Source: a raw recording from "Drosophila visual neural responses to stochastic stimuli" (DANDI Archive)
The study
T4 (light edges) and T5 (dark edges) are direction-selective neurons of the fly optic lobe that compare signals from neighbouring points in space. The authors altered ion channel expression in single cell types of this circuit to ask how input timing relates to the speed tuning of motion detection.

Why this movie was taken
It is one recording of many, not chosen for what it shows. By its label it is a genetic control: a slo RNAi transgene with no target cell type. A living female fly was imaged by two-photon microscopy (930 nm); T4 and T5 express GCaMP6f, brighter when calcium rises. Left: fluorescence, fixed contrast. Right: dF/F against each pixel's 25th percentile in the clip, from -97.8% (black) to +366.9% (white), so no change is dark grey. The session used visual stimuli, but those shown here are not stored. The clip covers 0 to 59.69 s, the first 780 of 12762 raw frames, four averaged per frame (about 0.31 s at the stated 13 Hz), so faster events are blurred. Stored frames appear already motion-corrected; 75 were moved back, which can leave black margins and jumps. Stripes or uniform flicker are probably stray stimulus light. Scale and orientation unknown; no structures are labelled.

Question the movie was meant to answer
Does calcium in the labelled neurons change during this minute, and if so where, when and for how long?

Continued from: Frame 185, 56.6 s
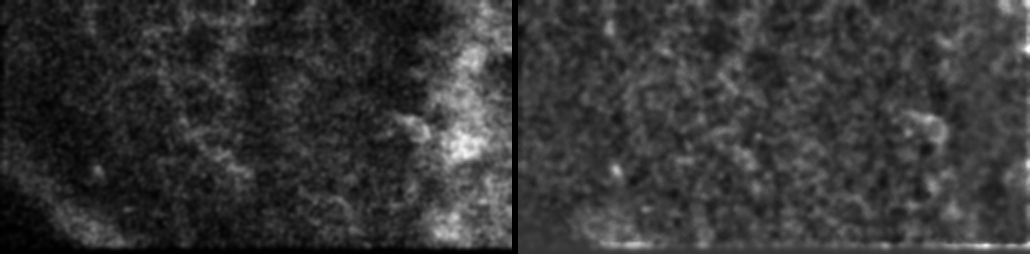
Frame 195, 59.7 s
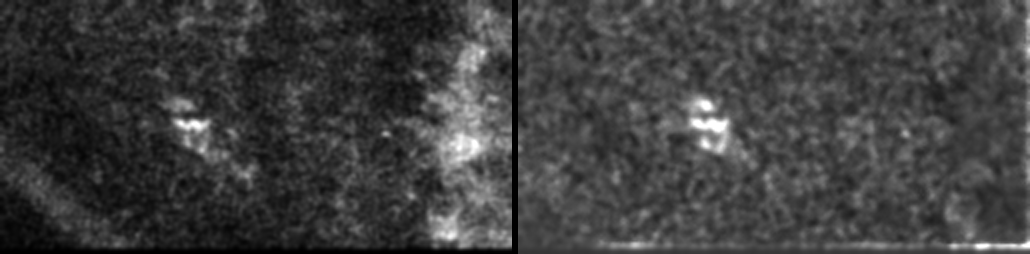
T4 and T5 neurites respond again on schedule, in the direction of the first two bouts. The display glow starts to rise just after 56 s, probably as another bright edge enters. Thin processes appear at 56.9 to 57.2 s, one where a process lit at 8.9 and 32.6 s, each time soon after the glow began to rise, although focus is also shifting here. At 58.5 to 58.8 s puncta brighten at the edge of the imaged field where the first bout began, at two sites, with a stronger spot nearer the band. By 59.1 s both sites are brighter and farther from that edge, the ring site now a dense cluster of varicosities. By 59.7 s the second site is nearly silent and that cluster has given way to branches still further on.

The dense band barely shifts, so focus change is unlikely. Successive neighbouring arbors are probably being driven, in the same two strips as in the first two bouts. The patch at the band's margin also rises by nearly 80% at 59.1 s, as it did at 34.5 s.

Strong ring bouts now recur about every 12 s, five times, two in one direction, two reversed, then one in the first direction again. That favours a repeated moving stimulus over spontaneous firing. Over this minute, the clear calcium changes are local and mostly under a second.

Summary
T4 and T5 neurons compare signals from neighbouring points in space. From other work, motion in the preferred direction depolarises them, calcium enters and GCaMP6f brightens; T4 favours bright edges and T5 dark ones (PMC7069908). Slo should be normal in this control. Most labelled tissue stayed near resting calcium. Small groups of neurites in the dim tissue responded in five bouts, each crossing the field from arbor to arbor in about two seconds: 10.5 to 12.6, 22.5 to 24.3, 32.9 to 35.4, 45.8 to 47.7 s, and from 58.5 s to the end. A thin process also lit near 9 and 32.6 s. The first, second and fifth bouts ran one way, the third and fourth the opposite way. An even glow, present where there is no tissue and so probably stray display light, rose during bouts one, three and five and fell during two and four. The likely drive is bright edges, then dark edges, moving first one way and then the other. Between bouts the neurites were silent, apart from one spot that rose twice between 39.1 and 41.5 s. The brain was displaced from about 37.5 s, settling after 49 s. The abrupt jumps between 38.5 and 47.1 s are mainly steps in frame alignment, but focus did change from 39.4 to about 42.5 s and drifted from about 50 s.

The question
Yes. Clear calcium rises are local, in the dim tissue beside the dense band, at the times above; the strongest are at 11.1 to 12.3, 22.8, 33.5, 35.1, 47.1 and 59.1 to 59.7 s. Individual sites stayed bright for 0.3 to 0.6 s, some for about a second; whole bouts lasted about two seconds, and the last is cut off. The dense band changed little, but its main clump rose about 33% at 12.9 s and 22% at 33.8 s, and a patch at its margin rose nearly 80% at 34.5 and 59.1 s. Four-frame averaging and the focus change could hide weaker events. The stimulus record is missing, so edge type, T4 versus T5 identity and true direction in visual space are inferred.

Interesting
1. Two other control flies show bouts at the same times, within about a second, and in the same order of directions. Separate brains share no internal rhythm, so a stimulus locked to the start of the recording almost certainly drives these responses. Confidence is high for that, moderate for alternating bright and dark edges. Align the full recordings to the stimulus file, and record in darkness.

2. Opposite directions use different strips of tissue. At each of two sites, bouts running one way occupy one strip and reversed bouts an adjacent one, whereas brightening and darkening bouts in the same direction share a strip. T4 and T5 cells of one preferred direction end in the same lobula plate layer, with upward and downward in layers 3 and 4 (PMC5582866), so the dim tissue may be terminals in neighbouring layers rather than dendrites. Confidence is high for the separation, moderate for the layers; why there are two sites is unknown. Stain the layers, and map all four directions.

3. One spot rose twice, at 39.1 to 40.3 and 41.2 to 41.8 s, under steady light and with no accompanying sequence. It may be spontaneous, or reflect a movement of the fly, since the brain was displaced then. Focus changed too, so confidence is low to moderate. Record the fly's movements, with a calcium-insensitive red marker to correct for motion.

